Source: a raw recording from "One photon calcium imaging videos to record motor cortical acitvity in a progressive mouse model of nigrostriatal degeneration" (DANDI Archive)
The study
MitoPark mice gradually lose nigrostriatal dopamine neurons, a model of progressive parkinsonism. The authors image primary motor cortex (M1) repeatedly, at several ages, in MitoPark and control mice during a reach-to-grasp task.

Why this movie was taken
It is one of many sessions in this longitudinal collection, not chosen for what it shows. MitoPark mouse ncb2769, 16 weeks, freely moving; reach times are not given. Viral CaMKII-GCaMP6f in excitatory neurons, listed as layer 5 corticospinal cells, brightens as calcium rises when a neuron fires. The field is seen from the side through a prism lens with a head-mounted one-photon microscope. Left: fluorescence with out-of-focus glow; any vessels look dark. Right: local dF/F minus its 25 px blur, zeroed at each pixel's 25th percentile, -0.6% (black) to +8.1% (white); active neurons appear as bright spots, but vessel edges can show with motion or width changes. Recorded at 20 Hz, 7 raw frames averaged per movie frame (about 0.35 s), so fast events are blurred; 0 to 59.45 s, a mid-session excerpt. No motion or bleaching correction; field-wide changes are removed at right. Scale not recorded; the view may be rotated or mirrored.

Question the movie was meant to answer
How does M1 neuron activity behave during the task at this age, for comparison with controls and other ages?

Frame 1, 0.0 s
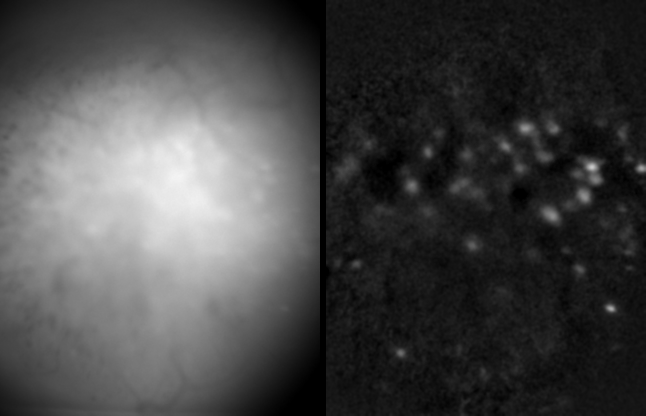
Excitatory neurons of primary motor cortex, listed as layer 5 corticospinal cells, are being read out through GCaMP6f. When such a cell fires, voltage-gated channels admit calcium, the sensor brightens, and the signal decays over some hundreds of milliseconds as calcium is pumped out, so a glowing soma marks recent spiking, probably a burst. Corticospinal axons carry motor commands to the spinal cord. Striatal dopamine influences this output through basal ganglia–thalamus loops, and midbrain dopamine neurons also innervate M1 directly; MitoPark mice lose nigrostriatal dopamine neurons progressively. The recording asks how M1 firing is organised at 16 weeks, while the animal moves freely in a reaching task.

At this moment a sparse subset is active: roughly two dozen compact, soma-sized dF/F signals, mostly gathered in a band across the middle of the field, with a tight cluster of strong cells toward one side and a few isolated ones beyond it. The band could be the labelled layer seen from the side, or simply where expression and focus are best. Raw fluorescence is mostly diffuse glow, probably from out-of-focus cells and neuropil. Silent neurons are invisible in dF/F, and without reach times this co-activity cannot be tied to movement, nor to dopamine loss without controls.

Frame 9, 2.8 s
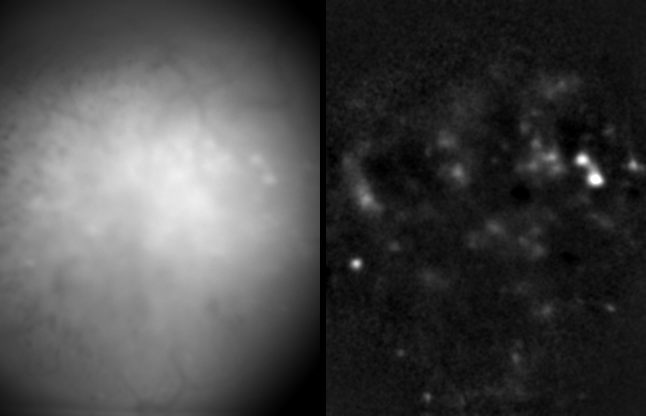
The active ensemble turns over within three seconds: the cells firing at the start fall quiet and a largely different set takes over. The first group fades over about 1 to 1.7 s, as expected if spiking tapers off while calcium is pumped out and GCaMP6f releases it. An isolated neuron at one edge is bright by 1.0 s and stays so through 2.8 s; since this sensor decays within some hundreds of milliseconds, it probably kept firing. From about 1.4 s, a neighbouring pair beside the original strong cluster climbs to the highest dF/F here, visible even in raw fluorescence, and by 2.4 s a looser central group has joined.

Isolated cells dim without changing position, so tissue motion is unlikely to explain the exchange. The elongated signal near one edge is less certain: defocused cells, neuropil or a vessel edge could produce it. Such handover could reflect successive movement phases or shifting input, but nothing here distinguishes them.

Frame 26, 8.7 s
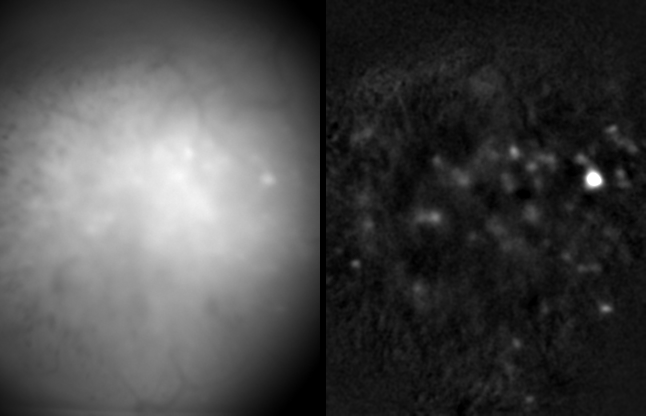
The population settles from a broadly shared bout of firing into activity dominated by one neuron. The loose central group noted earlier strengthens into a tight cluster whose members peak in turn between about 4.2 and 5.9 s, then fades over the next 2 s. The isolated edge neuron also dims, from bright at 4.9 s to faint at 8.7 s. Both declines outlast GCaMP6f's own decay, so spiking probably tapered rather than stopped at once.

The co-active pair comes apart: one cell weakens from about 4.5 s, while its neighbour stays at the display ceiling and keeps gaining, with a saturated core about twice as large and a stronger raw signal by 8.7 s. Adjacent neurons here can therefore share a bout yet end it independently. More than 6 s at the ceiling, still rising, implies repeated and perhaps accelerating spiking, possibly from sustained input, although abnormal calcium handling is possible.

Fine texture across the field at 8.7 s marks the start of a sideways tissue displacement. The faint new signals near the bright cell are already visible at 8.4 s, before it, so they may be real.

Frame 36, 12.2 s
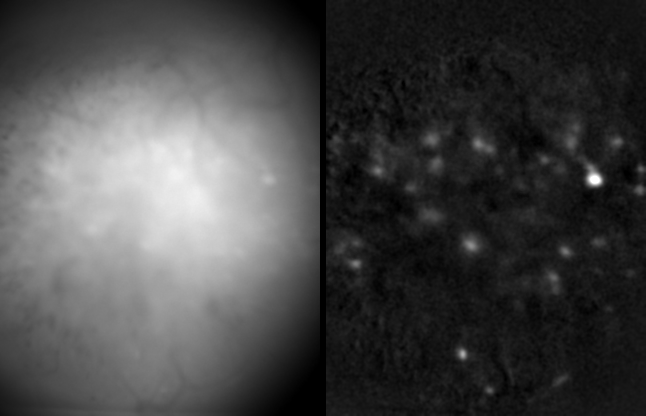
The population passes through a lull and then recruits another ensemble. Most cells of the central group are dim by 10.5 s, while the isolated edge neuron, faint at 8.7 s, fires again, peaking near 9.8 s and then waning slowly. A cell within the band comes on from 10.5 s, and others follow from about 11.2 s: a central neuron climbs steadily to 12.2 s, joined by several in the band and an isolated one well outside it. Their staggered onsets suggest spiking builds cell by cell, not as one synchronous volley.

The dominant neuron strengthens to about 9.1 s and has now held high calcium for over 10 s, but by 12.2 s its raw signal is weaker and its saturated core less than half as large, so firing is probably easing. The streak leading from it is a short stub when the tissue is still and lengthens when it is displaced, so most of it is probably a vessel edge, perhaps with a dendrite at its base.

Vessel outlines and texture flare at 9.1 to 9.4 s, the largest sideways tissue displacement of this interval, and more weakly from 11.2 to 11.9 s, perhaps as the mouse moves. The edge neuron and the new cells persist between and after these shifts, favouring real activity; any link to movement is unproven.

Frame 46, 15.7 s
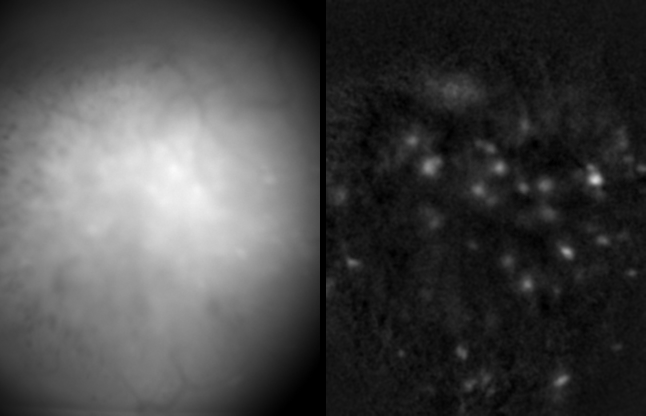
The ensemble that was building at 12.2 s hands over again, and the handover is staggered. The central neuron that led it fades over about 2 s. The isolated cell beyond the band wanes until 14.3 s, rebounds briefly near 15.0 s and fades again. A cell close to the isolated edge neuron flares and falls around 13.3 s. A neuron within the band strengthens by 14.0 s, peaks near 14.7 s and stays active, neighbours join between 14.0 and 15.7 s, and another cell further out comes on last. Separate onsets and decays argue against one shared volley; each cell probably follows its own mix of recurrent and thalamic input.

The dominant neuron, elevated for some 14 s, leaves the display ceiling after about 14.3 s and its raw signal is now weaker, consistent with slowing spiking. A compact spot beside it from about 12.9 s may be a second cell or a proximal dendrite.

A dark patch with a curved bright rim appears around 14.0 to 15.0 s, then weakens. Raw fluorescence dips slightly there while the tissue is displaced a little sideways, so a vessel changing width or a tissue shift is likelier than inhibition. The broad haze at 15.7 s could be out-of-focus cells or neuropil.

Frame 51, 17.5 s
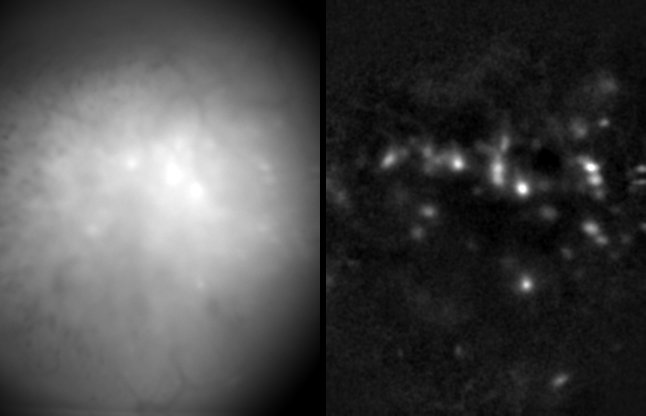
The population enters a strong shared bout, with calcium rising together in several band neurons over about 1.5 s. Three central cells climb steadily from about 16.4 s, and one reaches the display ceiling by 17.1 s. The raw fluorescence brightens at the same places, so the rise is not merely a product of background subtraction. The gradual climb suggests accumulating spikes under common thalamic or recurrent drive, though premovement activity cannot be tested here. An elongated signal joining the central group could be overlapping cells or a dendrite seen along its length.

Recruitment remains selective: a cell below the band keeps strengthening while another nearby fades. In the tight row to one side, the upper signal overtakes its neighbour by 16.8 s; if it is the spot noted beside the dominant neuron, a second cell now looks likelier than a dendrite.

The diffuse haze fades by 17.1 s, fitting transient out-of-focus activity. The dark patch returns, but subtraction around bright neighbours may deepen it, so inhibition cannot be inferred.

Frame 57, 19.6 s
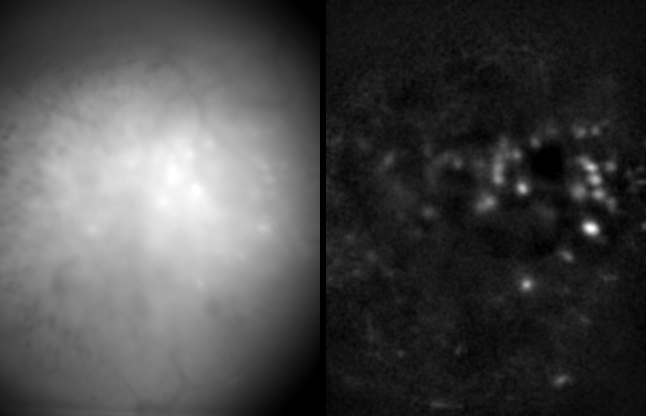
The shared bout reaches its height at about 17.8 to 18.2 s, then breaks up cell by cell while activity shifts toward one side of the ensemble. In the tight row the long-active neuron, which had been declining, flares again by 17.8 s and a third neuron joins beside it. Band neurons at the far end fade first, from 17.8 s, and are down to about a third by 19.6 s. The central elongated group peaks near 18.2 s, then dims over the next second, and the isolated cell below it wanes more slowly. Just below the row, a cell climbs from about 18.5 s to the display ceiling at 19.2 s, also brightening in raw fluorescence. These opposite trends probably reflect different synaptic drive to each cell.

As the elongated signal dims it separates into beads, favouring overlapping cells over a single dendrite. Several fainter signals appear from 19.2 s, one just below this group with a raw counterpart, but vessels sharpen too, so a small focus shift may have helped reveal them.

The dark patch enlarges, yet raw fluorescence inside it stays at or slightly above its own baseline while the glow around it is raised by 2 to 3%. Subtraction of that brighter surround can account for the patch, and no drop in calcium is needed.

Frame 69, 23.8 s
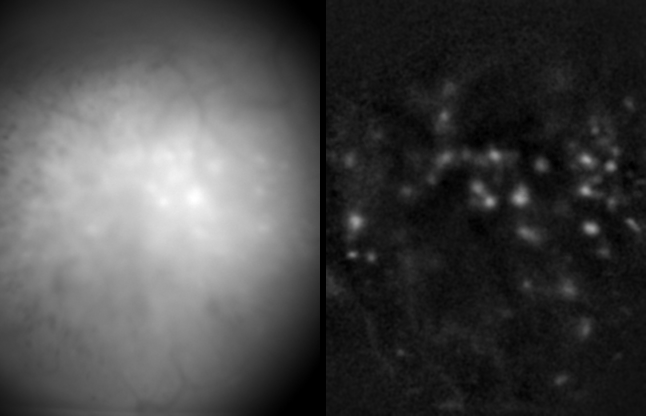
The population replaces its active members gradually, ending with a wider ensemble rather than another single dominant cell. The neuron that reached the ceiling at 19.2 s dims until about 21.7 s, then holds a moderate level; because GCaMP6f would otherwise keep decaying, it probably still fires at a lower rate. The beaded central group and the isolated cell below it fade over several seconds, while a band neuron beside them peaks near 21.0 s.

Just beneath that group, one neuron sharpens to a peak near 22.4 s and its immediate neighbour then strengthens a little. Another nearby cell brightens from 22.7 s, with a raw counterpart at 23.8 s. Cells at the far edge, faint at 20.3 s, strengthen by 23.8 s, so recruitment spans distant parts of the field, perhaps through a shared change in input. Within the tight row, the strongest cells also change.

The dark patch shrinks by 21.7 s as the glow around it subsides, and a soma-sized signal appears there at 22.4 s and again at 23.8 s. Raw fluorescence in the patch had stayed close to its own baseline, so it probably held a quiet neuron made to look dark by brighter surroundings, not one suppressed below baseline.

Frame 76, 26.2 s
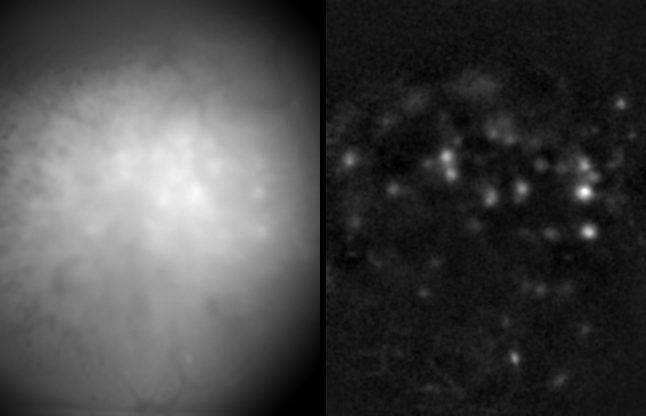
The population contracts from a wide ensemble to a few strong neurons, then recruits new members. The isolated cell beside the central group, probably the one noted within the dark patch, peaks around 24.8 s and fades over the next 1.5 s without moving, as expected for a brief spiking bout. In the tight row, one neuron reaches the display ceiling by 24.8 s, and the signal below it strengthens until about 25.9 s; both have raw counterparts, so they are probably receiving sustained drive. That lower signal is centred slightly off the neuron that peaked at 19.2 s, while the cell above it stays put, so an adjoining cell may have taken over there. A central cell dims, then recovers, while a pair in the band climbs from about 25.2 s and a distant cell appears at 25.9 s.

Small signals at both edges fade smoothly over 1 to 2 s from 23.8 s. The tissue shows almost no sideways displacement meanwhile, so waning spiking and calcium clearance are the likelier cause, although a small focus change cannot be excluded. The late haze above the band could be defocused cells or neuropil.

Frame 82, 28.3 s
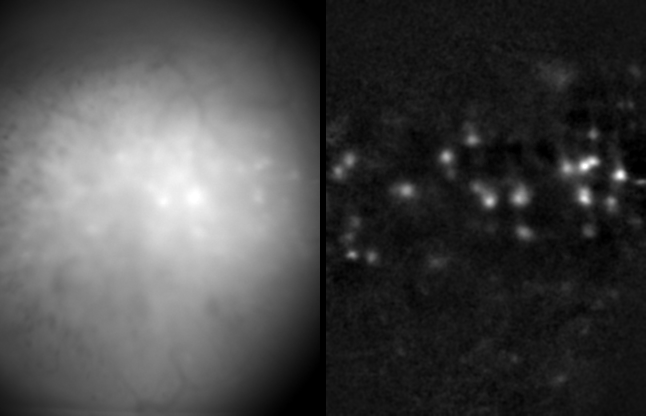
The population goes through a brief lull and then enters a new shared bout, with calcium rising across the band over about 1.5 s. Two central neurons dim until about 26.9 s, then climb together to 28.3 s and stand out in raw fluorescence, so renewed spiking is likely. The upper neurons of the tight row and a cell beyond them start rising at about the same time, 27.3 s, and reach the display ceiling. This near-parallel climb suggests a common increase in excitatory drive, though not necessarily a motor command.

Recruitment remains selective. In the middle of the row, the neuron that had been near the ceiling fades while one touching it from below climbs, both with matching raw changes, so firing passes between two adjacent cells. The row's lowest neuron fades steadily, as does the lower cell of the band pair, while its partner stays active. Cells far below the band also quieten.

Sharp spots at both edges and a thin streak emerge together; sideways displacement is slight, but a small focus change may contribute there. The dark patch widens as its neighbours brighten; subtraction may deepen it, and it is not evidence of inhibition.

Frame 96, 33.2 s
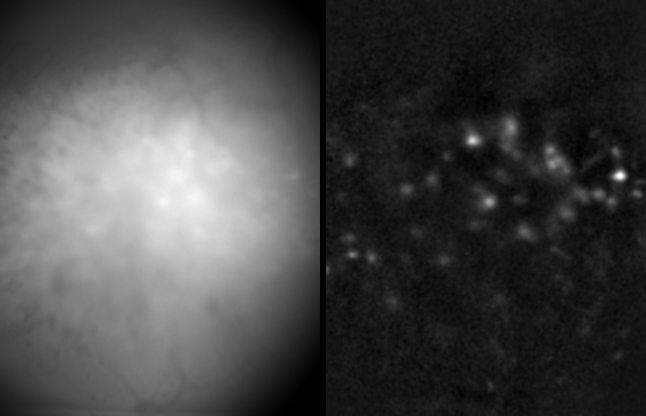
The shared bout peaks at about 28.7 s and unwinds over several seconds while one neuron keeps firing and a new group is recruited. The upper and lower cells of the tight row, still strong at 29.0 s, weaken sharply by 30.8 s. The cell beyond them that joined at the start of the bout stays near the display ceiling, looks strongest around 30.8 to 31.5 s and then shrinks by 33.2 s. It keeps a raw counterpart, so it is probably spiking repeatedly even though its neighbours have lost drive. The central pair also separates: one cell fades by 32.5 s while its partner persists.

Another band neuron climbs from about 29.0 s to a peak at 30.4 s and then wanes, and the cell at the band's upper edge dims at 31.5 s, then recovers, suggesting a second burst. Within the row's territory a cell silent until 30.8 s comes on by 31.8 s, and from 32.5 s a loose group between the centre and the row strengthens. A blurred, elongated signal also emerges at the edge of the dark patch, which was deepest around 31.5 s. Raw glow rises broadly there by 33.2 s, so defocused cells probably contribute, but vascular change or tissue shift remains possible.

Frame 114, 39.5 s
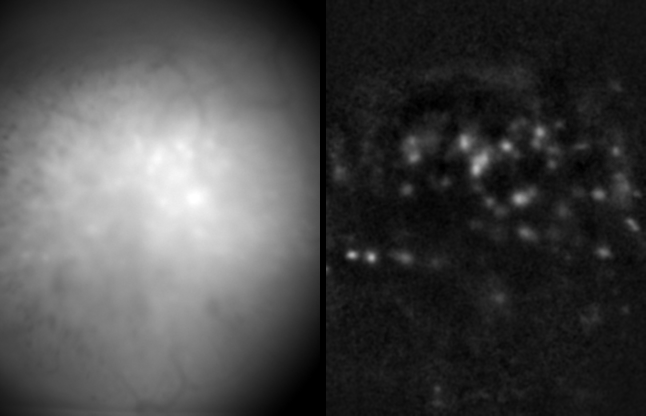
The population sinks into a lull near 34.3 s, passes activity between individual neurons, then recruits a new central group. The cell beyond the tight row, at or near the display ceiling from 28.3 s, weakens steadily from about 33.6 s and is dim by 36.4 s as its drive probably falls. Within the blurred signal noted at 33.2 s, two adjacent neurons fire in turn: the lower one comes on abruptly and peaks at 35.0 s, then the one just above it climbs to the ceiling from 36.4 s, peaks near 37.1 s and fades. Both have raw counterparts, so that signal now looks at least partly cellular. A group along the band toward the opposite side strengthens from 35.3 to 36.4 s and largely wanes by 38.5 s.

A dark patch deepens beside the second neuron while raw fluorescence inside it stays close to baseline, so subtraction of brighter surroundings probably produces it. By 39.5 s several soma-sized signals occupy or border it and raw fluorescence there rises clearly: quiet neurons have begun to fire. Lower down, another cell climbs from 36.4 s to 37.1 s, dips, and recovers at 39.5 s. The arc-shaped haze above the band and sharper vessels leave a slight focus shift possible, though sideways displacement is minimal.

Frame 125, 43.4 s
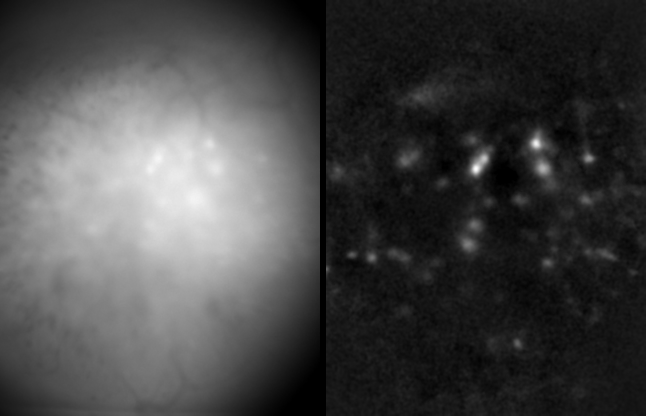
The population narrows from the broad central burst at 39.5 s to a few neurons, which are recruited in sequence. The neuron that held the ceiling near 37 s is faint by 40.9 s, while the elongated central signal, lying where the earlier dark patch was, resolves into two touching cells. Both are moderate at 39.5 s; one strongly brightens first while the other dips, then the other rises sharply by 42.0 s and is the stronger of the two at 43.4 s. Both have raw counterparts, so this is probably two adjacent cells with staggered spiking, not one elongated cell.

Across the new dark zone on the pair's other side, one neuron climbs from 40.9 s to 42.7 s, and the cell above it rises sharply afterwards. Below the central pair, a neuron active from 40.9 to 42.0 s fades as its lower neighbour strengthens. These local handovers could reflect recurrent excitation, but separately timed inputs would look the same.

At 43.4 s a distant compact signal carries a thin process, perhaps a soma with its apical dendrite; a vessel edge is possible, since haze reappears above the band.

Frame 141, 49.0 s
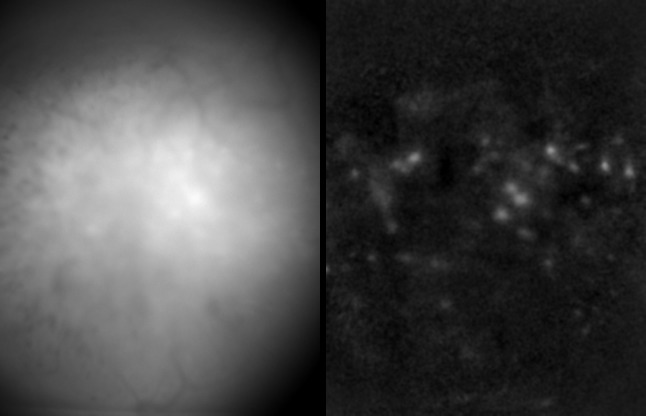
The population recruits a broad ensemble, sinks into a lull, then starts a different central group. By 44.4 to 45.1 s cells are active across the band and well below it, while the touching central pair weakens. Of the two neurons across the dark patch, the upper peaks at 43.7 s and the lower near 44.8 s; a neuron between them and the band's lower side peaks around 46.2 s, and the cell beneath that stays strong to 47.2 s. Their fixed positions favour staggered spiking over movement, though whether one cell drives the next is unknown.

The strongest activity then moves to a second distant cell, near the one with a process at 43.4 s. It climbs from 45.5 s to almost the display ceiling at 46.9 s and is still active at 49.0 s. It too carries a thin process, oriented like the first, making apical dendrites more plausible, although vessel edges remain possible.

Most other signals are weak by 47.9 s, so shared drive has probably dropped. By 49.0 s the 46.2 s neuron recovers alongside two newly active neighbours, matching brighter raw glow there, and another pair starts across the band. The original dark patch has largely filled by 45.1 s and another darkens elsewhere by 49.0 s, so these patches need not mark one fixed vessel.

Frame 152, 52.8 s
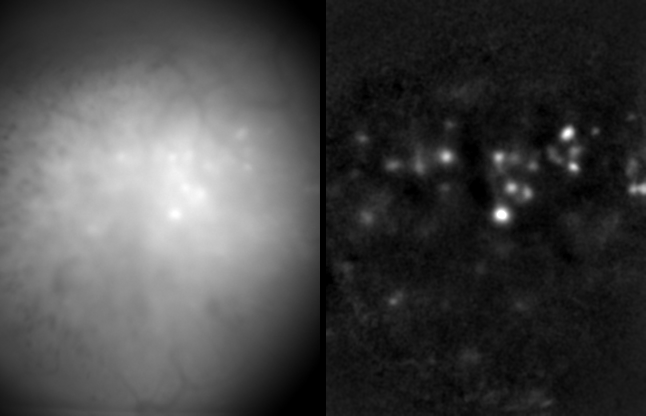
The population moves from moderate, scattered activity into a stronger bout, built cell by cell over about 2 s. Of the central neurons active at 49.0 s, the lowest holds a moderate level until 51.1 s, then climbs to the display ceiling by 52.1 s with a clear raw counterpart, probably because its spiking accelerates. Its upper neighbours weaken first; by 52.8 s one has rebounded above its earlier level and an adjoining cell has strengthened, while the one that led at 49.3 s stays faint. Above the tight row, a neuron comes on by 50.4 s and climbs steadily to 52.8 s. In the short chain beneath it, the two upper cells fade while the lowest strengthens. Opposing trends among neighbours again argue for cell-specific input within any shared increase in drive.

On the opposite side, the lower cell of the pair overtakes its partner, then fades after 51.4 s as another neuron brightens exactly where the 49.0 s dark patch lay. Raw fluorescence there had been low together with its surroundings, so the patch probably held this cell at rest and is not evidence of inhibition. The blurred elongated signal below the pair swells and fades, fitting defocused cells or neuropil.

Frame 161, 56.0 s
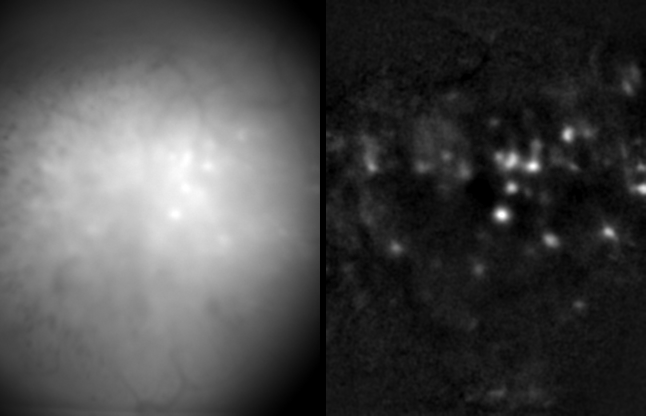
The population keeps one neuron firing while activity spreads sideways through the central group and then to scattered cells below the band. The lowest central neuron, at the display ceiling since 52.1 s, strengthens until about 54.2 s, then its saturated core shrinks to less than a quarter by 56.0 s. It remains bright with a clear raw counterpart, so it is probably still spiking, but more slowly. The two cells just above it weaken together until about 54.6 s, but only one recovers by 56.0 s. In the upper central group, a second cell overtakes the first by 54.2 s, then a third climbs to the ceiling by 56.0 s. This sequence could reflect local recurrent excitation or separately timed inputs.

The cell across the former dark patch fades over about 2 s, suggesting falling drive, whereas the neuron above the tight row dims by about a third and then levels off, so it probably keeps firing. Below the band, one isolated neuron strengthens to 55.6 s and two more become distinct by 56.0 s with raw counterparts. Haze and vessel outlines also emerge then, so a slight tissue or focus shift may exaggerate this late recruitment.

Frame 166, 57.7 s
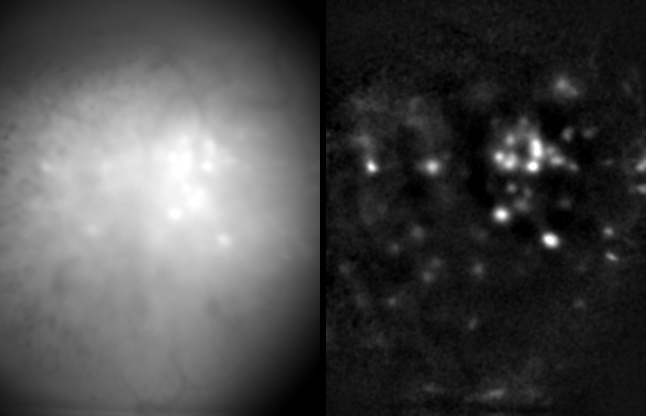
The population enters another shared bout, with calcium rising through a densely packed upper central group over about 1 s. Cells above and beside those already active join from 56.7 s, and by 57.7 s they form a ring of adjoining somata. Raw fluorescence brightens broadly there too, so defocused cells or neuropil probably share the increased drive. Across the band, one neuron climbs from 57.0 s and another strengthens further out.

Recruitment stays selective: the cell above the band dims, as does the one just above the lowest central neuron, which itself remains strong. An isolated neuron below the band climbs to the display ceiling by 57.0 s and holds, with a clear raw counterpart, while a neighbour further out fades. Vessel outlines weaken as this neuron rises, so its late recruitment at 56.0 s now looks neuronal rather than a focus shift. The dark surround of the central group is probably deepened by subtraction, and does not show inhibition.

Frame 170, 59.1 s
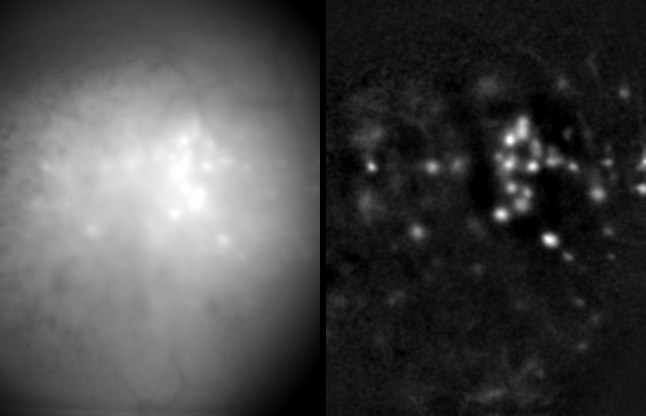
The population keeps its shared bout going but redistributes it within the central group. In the ring of somata, cells on the side that led at 57.7 s dim from about 58.4 s, while those at the ring's top climb steadily to 59.1 s. The trio just below the ring strengthens by 58.4 s and holds, including cells that had been dimming, so they have probably regained drive. Fixed positions and opposing trends favour cell-specific spiking over tissue shift, although signals from such crowded cells overlap.

The lowest central neuron and the isolated one below the band stay strong but lose some of their saturated core by 59.1 s, suggesting that firing eases. A smaller signal appears beside the isolated neuron by 58.4 s, with a faint raw counterpart; a second cell or a dendrite would fit. Another cell toward the near edge rises from 58.8 s, while scattered signals far below the band mostly fade. Thin streaks nearby make slight movement possible there.

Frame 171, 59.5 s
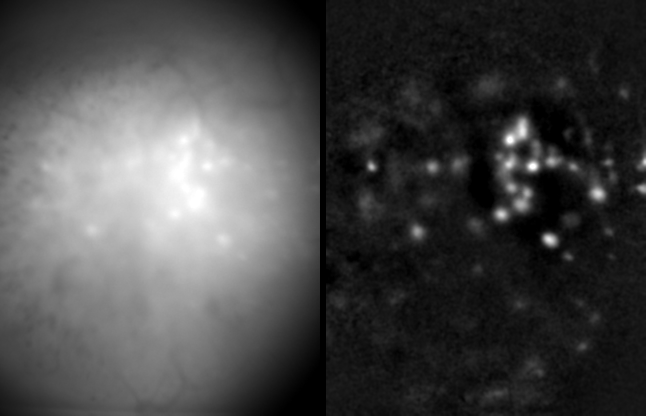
The shared bout is still under way when the excerpt ends, with the same neurons active and only small changes over this single 0.35 s step. The ring's top cells stay strong and one on its lower side brightens slightly, while the lowest central neuron and the isolated one below the band dim a little further. That continues their earlier decline and fits slowing spiking as calcium is cleared. A band neuron toward the tight row's side brightens modestly, and a faint, blurred signal appears in the dark surround above the isolated neuron. It could be a defocused cell starting to fire, but one frame cannot establish that.

Across the minute, this population repeatedly formed bouts while individual cells started and stopped at their own times, some staying active for many seconds. Onsets bunch together more than independently timed cells would, and the diffuse field glow rises when more cells are active, so some common drive is likely. The overlap of the long signals themselves barely exceeds chance, so much of each bout may be cells with their own inputs happening to coincide. Whether these bouts accompany reaches, or are altered by dopamine neuron loss, needs behavioural timing and control mice.

